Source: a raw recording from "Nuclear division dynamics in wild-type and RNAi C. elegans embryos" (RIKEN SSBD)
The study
A collection of 3D time-lapse recordings of early C. elegans embryos, either wild type (N2) or with one gene silenced by RNAi, made to measure nuclear division dynamics.

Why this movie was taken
It is one recording of many, and was not selected for what it shows, so it may be uneventful. It follows one embryo after RNAi of taf-9 (T12D8.7), a gene named for a subunit of the general transcription factor TFIID (general knowledge, not stated in the record). Imaging is label-free DIC: there is no fluorescent marker, and contrast comes from optical gradients in the specimen. The six panels (three across, two down) are six focal planes of the same embryo, 3.5 µm apart, in reading order, so a nucleus can pass from one panel to the next. Scale 0.158 µm per pixel. There are 180 frames, 40 s apart, from 0 to 119.3 min; time since fertilisation is not recorded and anterior is not marked. Each frame was shrunk and divided by its median brightness, so overall brightness changes are not informative. In this copy 24 frames are missing and appear black; these are not biological events. There is no wild-type embryo in the same file for comparison.

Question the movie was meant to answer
When and where do nuclei divide in this embryo after taf-9 RNAi, and do the timing and arrangement of divisions differ from wild type?

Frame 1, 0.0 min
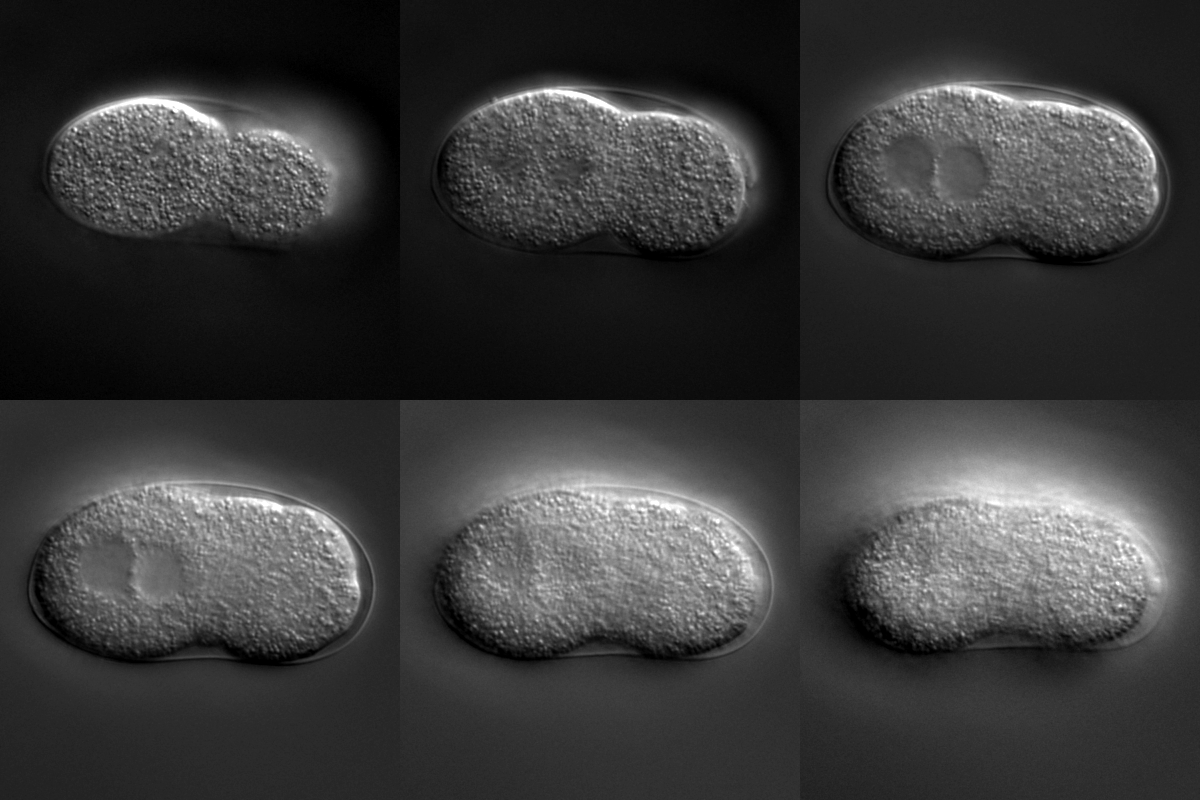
This is a one-cell *C. elegans* embryo inside its eggshell, a zygote whose cytoplasm is packed with yolk and lipid granules. These granules give the DIC texture, and nuclei exclude them and so appear smooth. Normally the maternal and paternal pronuclei meet, centre and rotate with their centrosomes, then enter mitosis. PAR polarity shifts the spindle toward the posterior, giving a larger AB and a smaller P1 that divide on different clocks.

Here two similar-sized pronuclei already lie side by side in the middle planes, with a thin strip of cytoplasm between them, so they have just met or are about to. A pseudocleavage furrow still pinches the cell. The two lobes are one cell, because cytoplasm runs between them in the central planes. Pronuclei in wild type meet in the posterior half, and these lie about a third of the way from one end, so that end is probably posterior. The small gap at the opposite pole may be where the polar body sits.

The test is whether depleting TAF-9 alters division timing or placement. Maternal products drive the first cycles in other work, so I would expect any transcription defect to show later. Fertilisation, migration and furrowing look to have worked so far.

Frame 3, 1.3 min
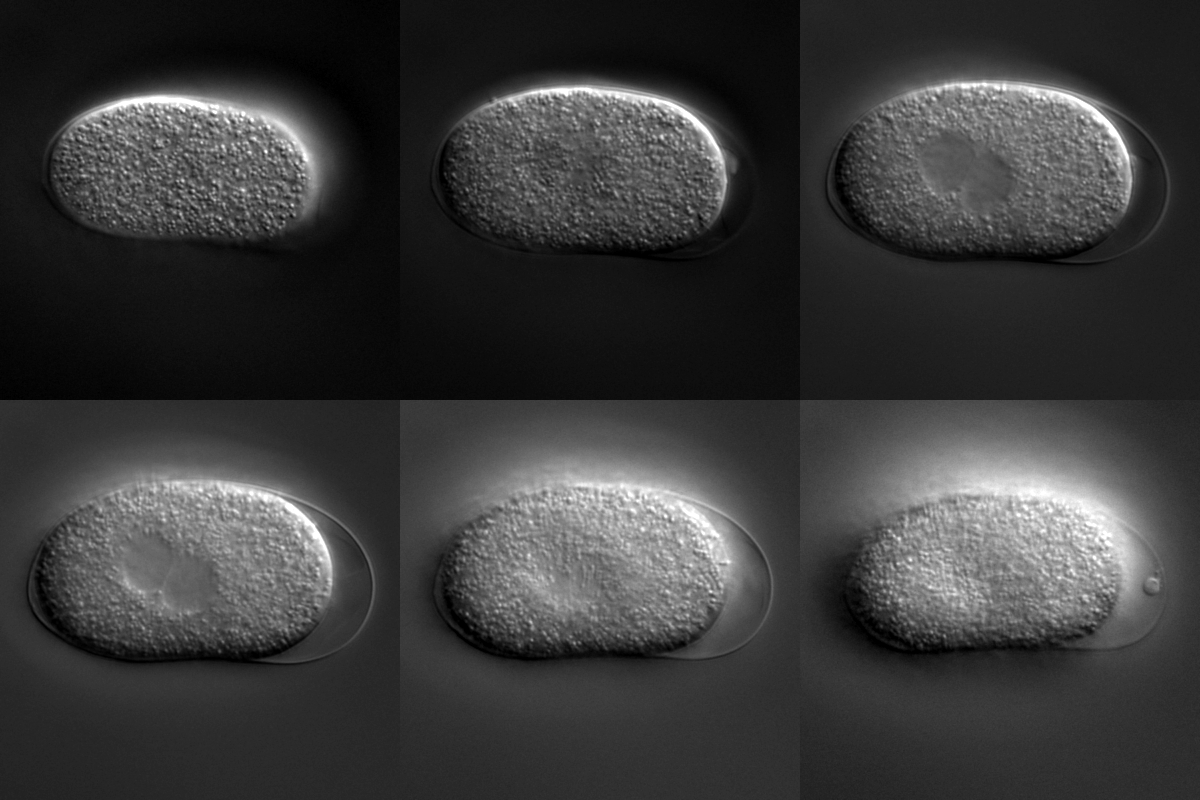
The zygote has ended pseudocleavage and is now centring and rotating its joined pronuclei. The furrow is almost gone by 0.7 min, so anterior actomyosin contractility has probably relaxed. With volume roughly conserved, the cell fills out at its waist and shortens, pulling away from the eggshell at one pole. A small round body lies in the space opened there, most likely a polar body, which strengthens the case that this end is anterior.

The pronuclei now press together along a thin seam, settling the earlier doubt about whether they had met. The pair has moved from about a third to nearly half of the cell length from the presumed posterior end, and the line joining them has tilted some 30° off the long axis. In wild type, dynein pulling on astral microtubules drives this, swinging the centrosomes onto the long axis. The visible seam suggests the envelopes have not yet broken down. Nothing here points to a defect.

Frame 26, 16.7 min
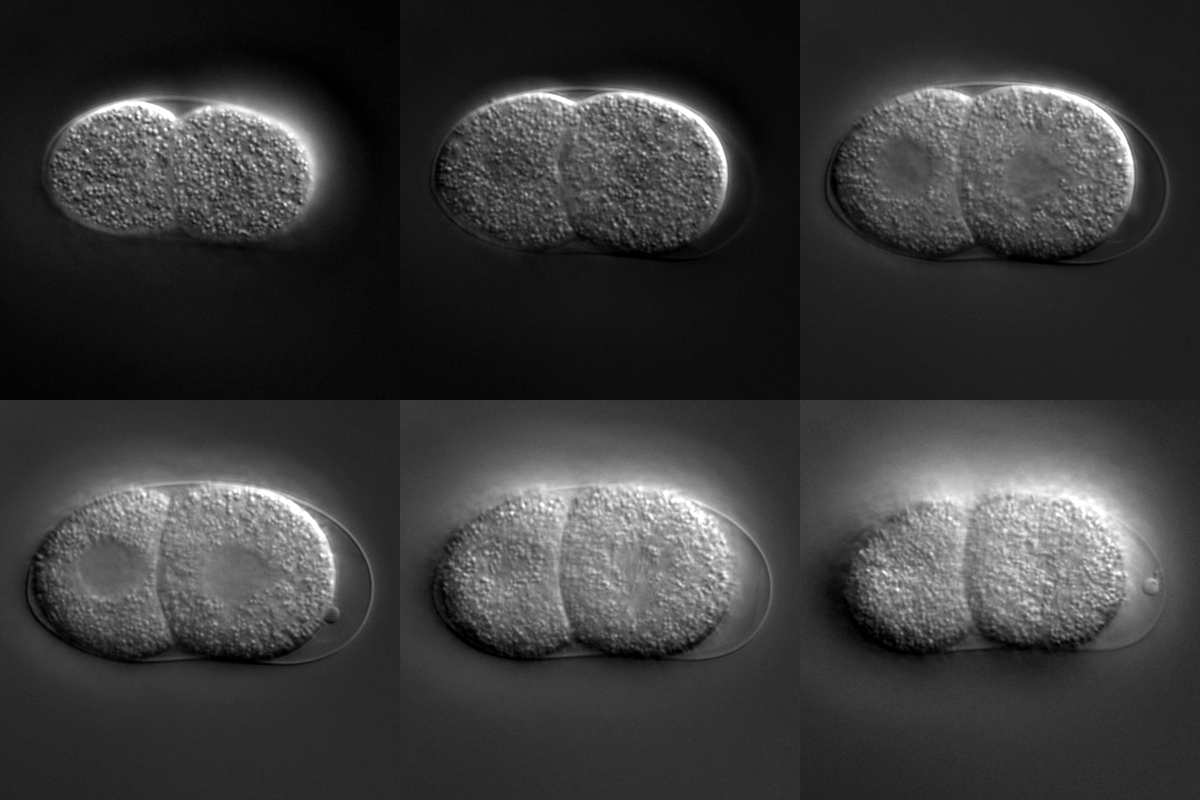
The zygote has completed its first mitosis, giving a larger AB beside the polar bodies and a smaller P1 at the opposite end, which confirms the inferred axis. The pronuclear outlines and seam are lost by 4.0 min, consistent with envelope breakdown and spindle assembly. At 6.7 min the spindle poles clear granules from both halves while a furrow cuts in, deeper on one side. By 8.7 min it has made two cells with nuclei already re-forming, the boundary slightly nearer the posterior. PAR-directed cortical pulling on the spindle probably set that offset.

The daughters now behave differently. P1's nucleus, near the posterior cortex at 14.0 min, has moved back toward the cell centre, probably with its centrosomes as in wild type, and stays sharply bounded. AB's larger nucleus has blurred edges, suggesting it is nearing mitosis first. AB also bulges into P1, perhaps through mitotic rounding. Asymmetry and order look normal after taf-9 RNAi; AB–P1 timing awaits their divisions.

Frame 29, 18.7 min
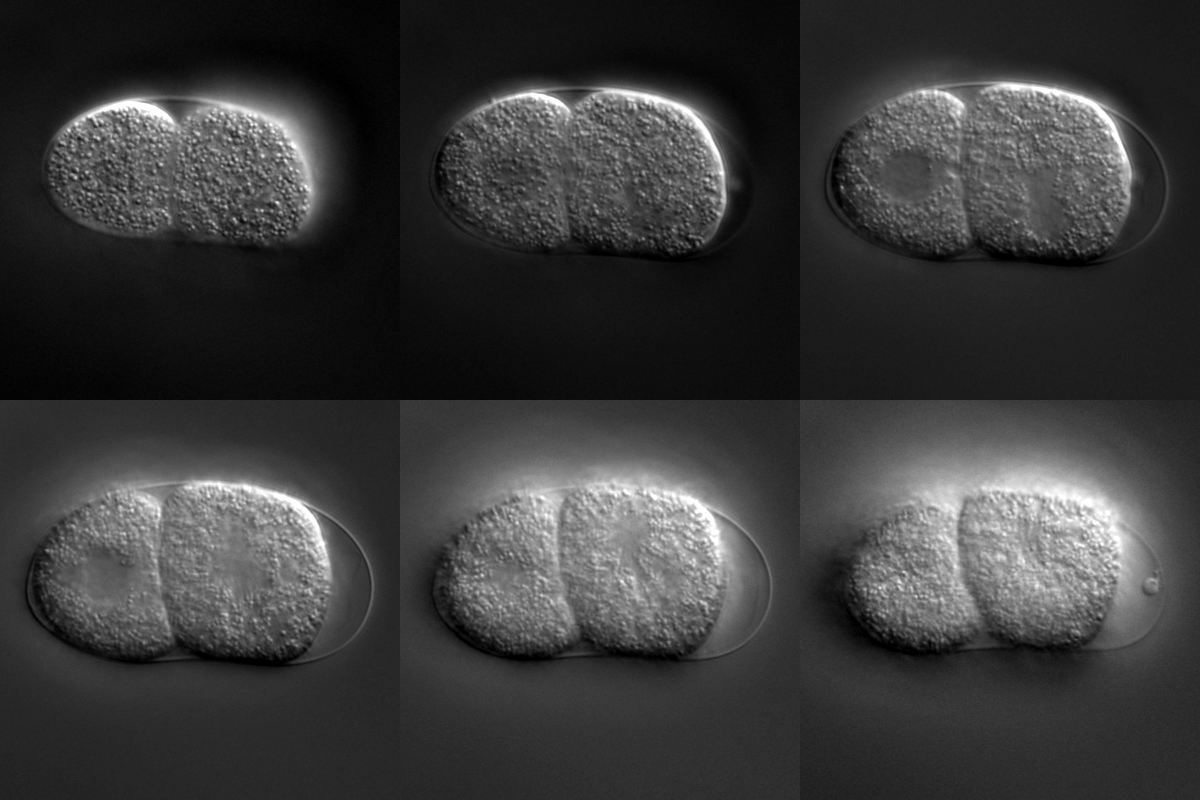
AB has gone through envelope breakdown and appears to have reached anaphase while P1 is still approaching mitosis, so the daughters are dividing on separate clocks. AB's nuclear outline fades by 17.3 min and dissolves into an ill-defined clearing at 18.0 min. By 18.7 min two granule-poor areas lie toward opposite flanks of AB and in different focal planes, with faint rays around one. These are probably the spindle poles, where astral microtubules exclude yolk, giving a spindle transverse to the long axis and tilted in depth, as in wild-type AB.

AB becomes boxier, its anterior face flattening as the cell widens crosswise, probably from spindle elongation and cortical tension. Curved folds on its deepest imaged surface may be the start of furrowing, but no furrow yet separates daughters.

P1's nucleus stays round and sharp through 18.0 min, then blurs slightly, perhaps nearing breakdown. AB-first order and spindle orientation look normal; the exact lag remains unmeasured.

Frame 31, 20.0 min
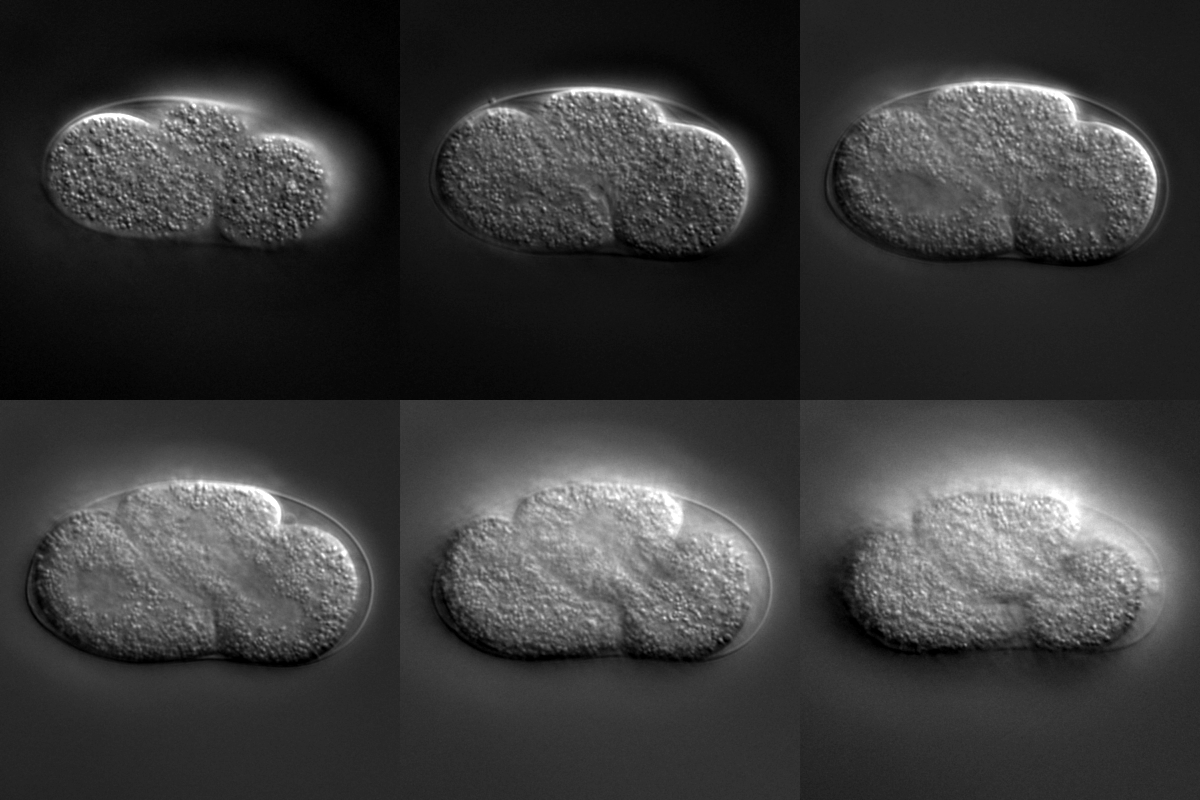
AB is now in cytokinesis, and its daughters are sliding out of line as they separate. One moves forward into the former anterior gap, while its sister slips back over one flank of P1. By position these are presumptive ABa and ABp, which makes that flank the future dorsal side. A deep notch now separates them at the surface, but no continuous boundary shows through the middle planes, so the furrow is probably incomplete. Their granule-poor areas still lie at different depths, supporting the tilted spindle inferred earlier. As in wild type, a transverse spindle elongating in a narrow eggshell probably skews this way because the shell confines it.

P1 is displaced and stretches along the opposite, presumptive ventral side. Its once-round nucleus is now a poorly bounded, elongated clearing, suggesting envelope breakdown and mitotic entry roughly two minutes after AB. That lag is close to wild type in other work; P1 shows no furrow yet. This arrangement gives no sign of a taf-9 RNAi defect.

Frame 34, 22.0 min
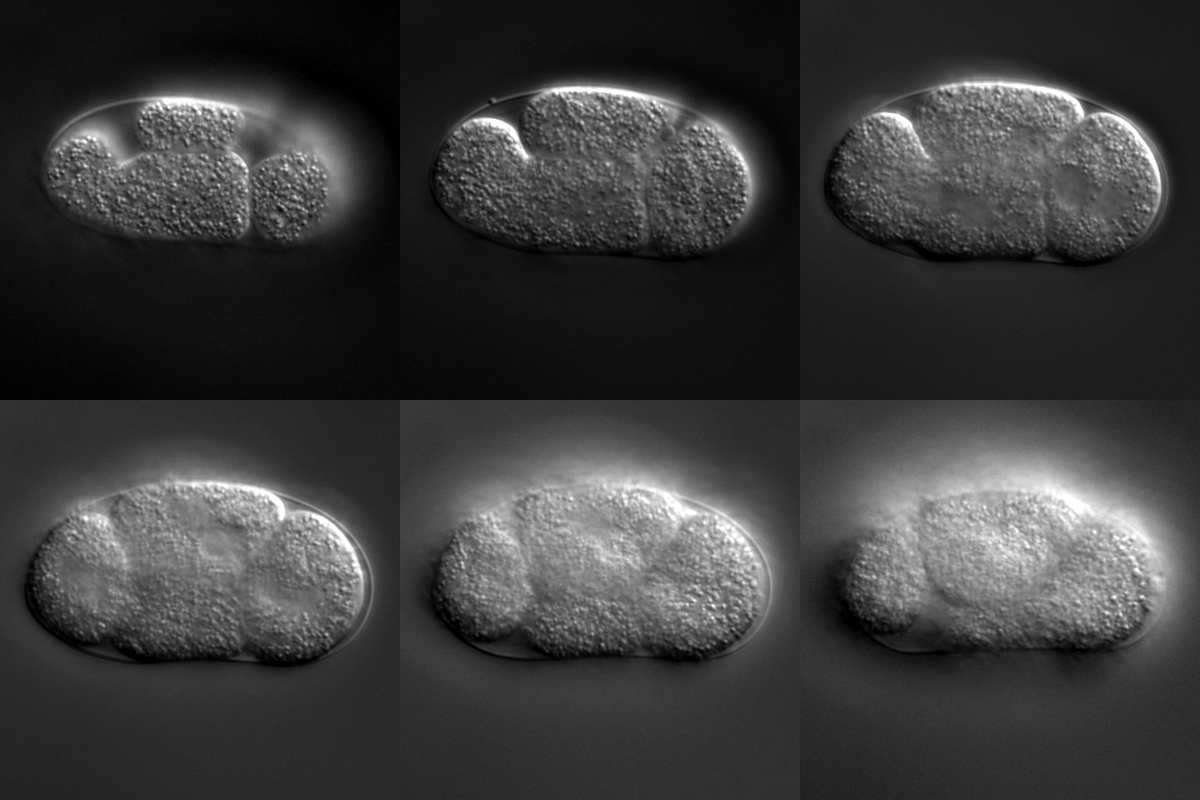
P1 is now dividing, two minutes or less after AB's deep furrow. Between 20.7 and 21.3 min P1 lengthens along the ventral side and its anterior end pushes toward ABa, as expected if its spindle is elongating along the anterior-posterior axis. By 22.0 min a furrow cuts in between presumptive EMS, wedged beneath ABp, and P2 at the posterior pole. It enters mainly from the dorsal side in shallow planes, where cytoplasm still joins the two ventrally, so cytokinesis is incomplete. EMS looks larger than P2, as PAR-directed spindle displacement would produce in wild type.

ABa and ABp now appear separated by continuous boundaries, and a small smooth area in each probably marks a re-forming nucleus. The cells are settling into the wild-type diamond, with ABp reaching deeper than EMS, so the embryo is viewed obliquely. The AB–P1 lag, transverse versus axial divisions and unequal P1 daughters give no sign of an early taf-9 RNAi effect.

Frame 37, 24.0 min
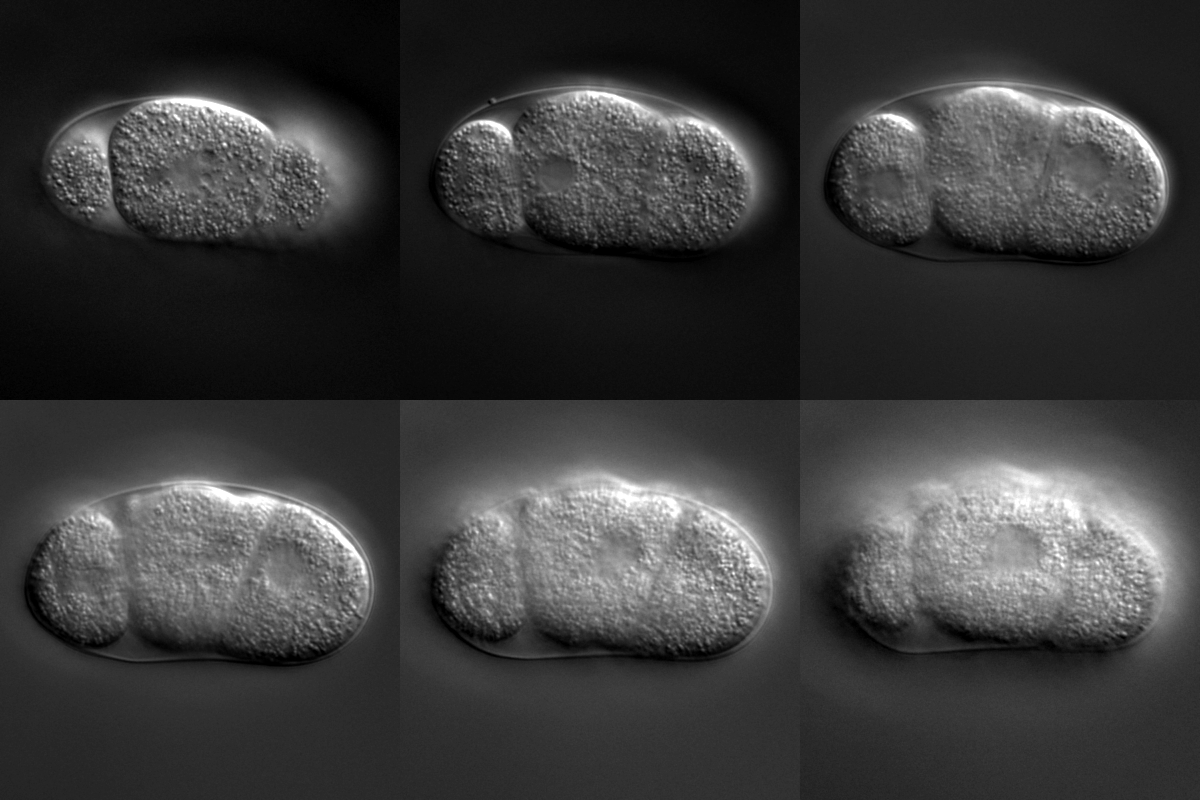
P1 has finished dividing, and the four cells have rolled together about the long axis inside the shell. By 22.7 min a continuous boundary separates P2 from EMS, with P2 the smaller cell. ABp still capped EMS's dorsal side in the first plane then; by 24.0 min EMS alone fills that middle region and ABp lies behind it, its nucleus in the last two planes. The future dorsal side therefore now faces through depth rather than toward one flank. A speck on the eggshell stays put in the same plane, so the shell itself did not turn. Cortical tension, adhesion and shell confinement probably drive this repacking; cortical flows may add torque.

All four cells have interphase-like nuclei: EMS's in the second plane, close to P2, and those of P2 and ABa in the third and fourth. Mitotic exit thus succeeded in both lineages. The altered view alone is no evidence of a taf-9 RNAi defect.

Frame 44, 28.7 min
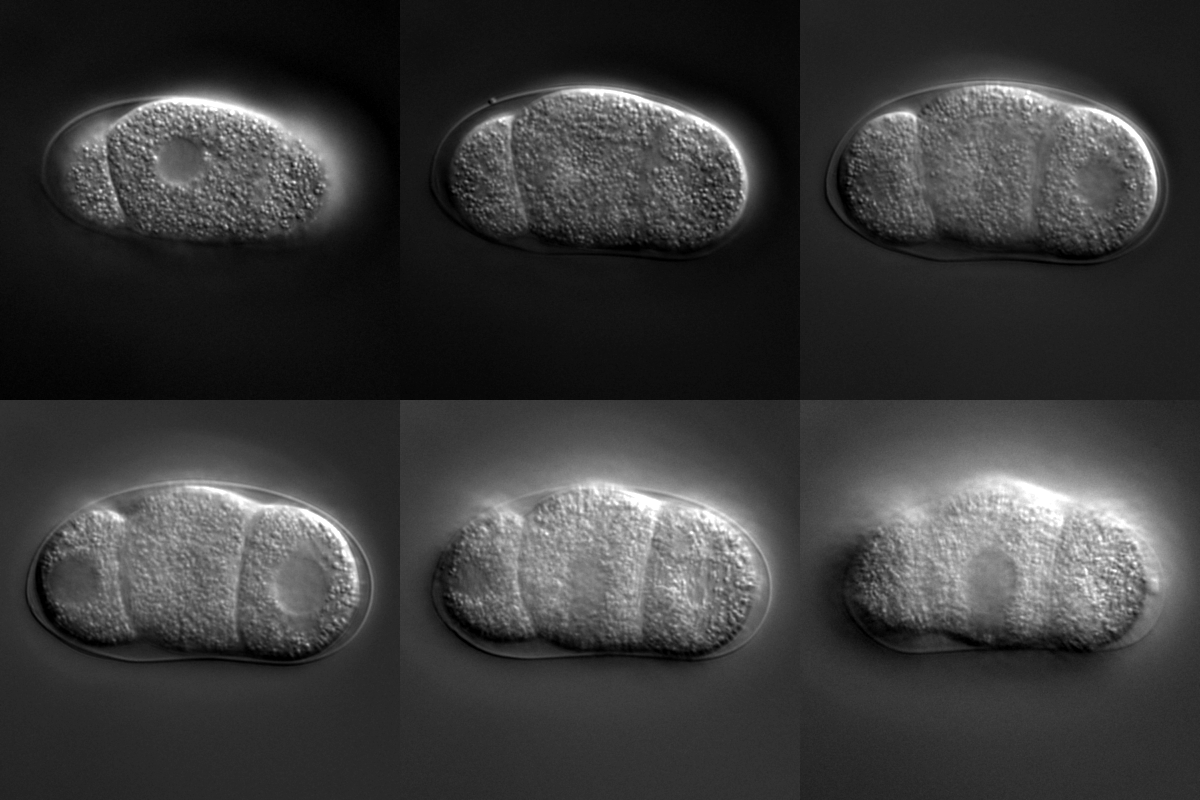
The four cells are in interphase: their nuclei grow, move within the cytoplasm and stay sharply bounded, with no new furrow. ABa's nucleus is clearly larger by 28.7 min, probably because nuclear import and DNA replication expand it before the next division. EMS's nucleus starts near P2 in the second plane, spans the first two planes at 25.3 min, then lies in the first, nearer mid-cell. It has probably moved away from P2 and toward the ventral surface with its centrosomes, although some rolling of the cell could contribute. ABp's nucleus stays deep, and at 28.7 min is drawn out across the long axis.

The cells also pack more tightly. Clefts beside P2 and ABa shallow as contacts flatten and straighten, which suggests adhesion gaining on cortical tension. In wild type, P2 contacts at this stage signal to ABp through Notch and to EMS through Wnt; this DIC movie cannot report either. Roughly nine minutes after AB's cytokinesis, continued interphase gives no sign of a taf-9 RNAi delay.

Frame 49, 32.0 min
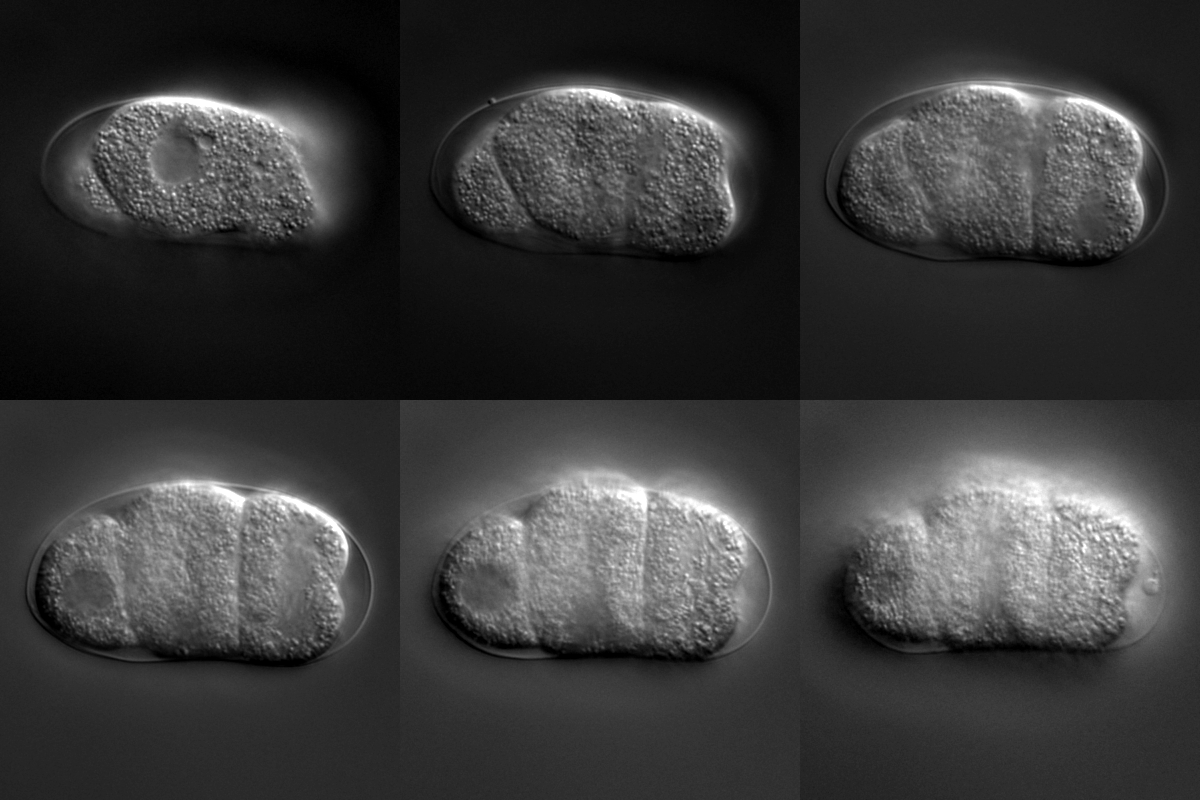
ABa has gone through mitosis and begun cytokinesis, with ABp close behind or in step, while EMS and P2 still hold intact nuclei. ABa's nucleus loses its boundary between 29.3 and 31.3 min, consistent with envelope breakdown, and its anterior face then flattens. By 32.0 min a furrow cuts in from that free surface through several planes, between granule-poor areas toward opposite flanks, probably the spindle poles or re-forming nuclei. The furrow is still shallow, so cytoplasm joins the two halves.

ABp's deep nucleus also fades by 31.3 min, but it shows no clear furrow. With the ventral side facing the viewer, ABa's transverse division runs left-right, as in wild type; any handed skew is not yet clear.

EMS's nucleus enlarges but stays in interphase or prophase, and P2's moves slightly deeper as EMS overlaps it. AB descendants therefore keep the faster clock. About 12–13 minutes separate the AB and ABa furrows, close to the preceding cycle's interval, so nothing suggests a taf-9 RNAi delay.

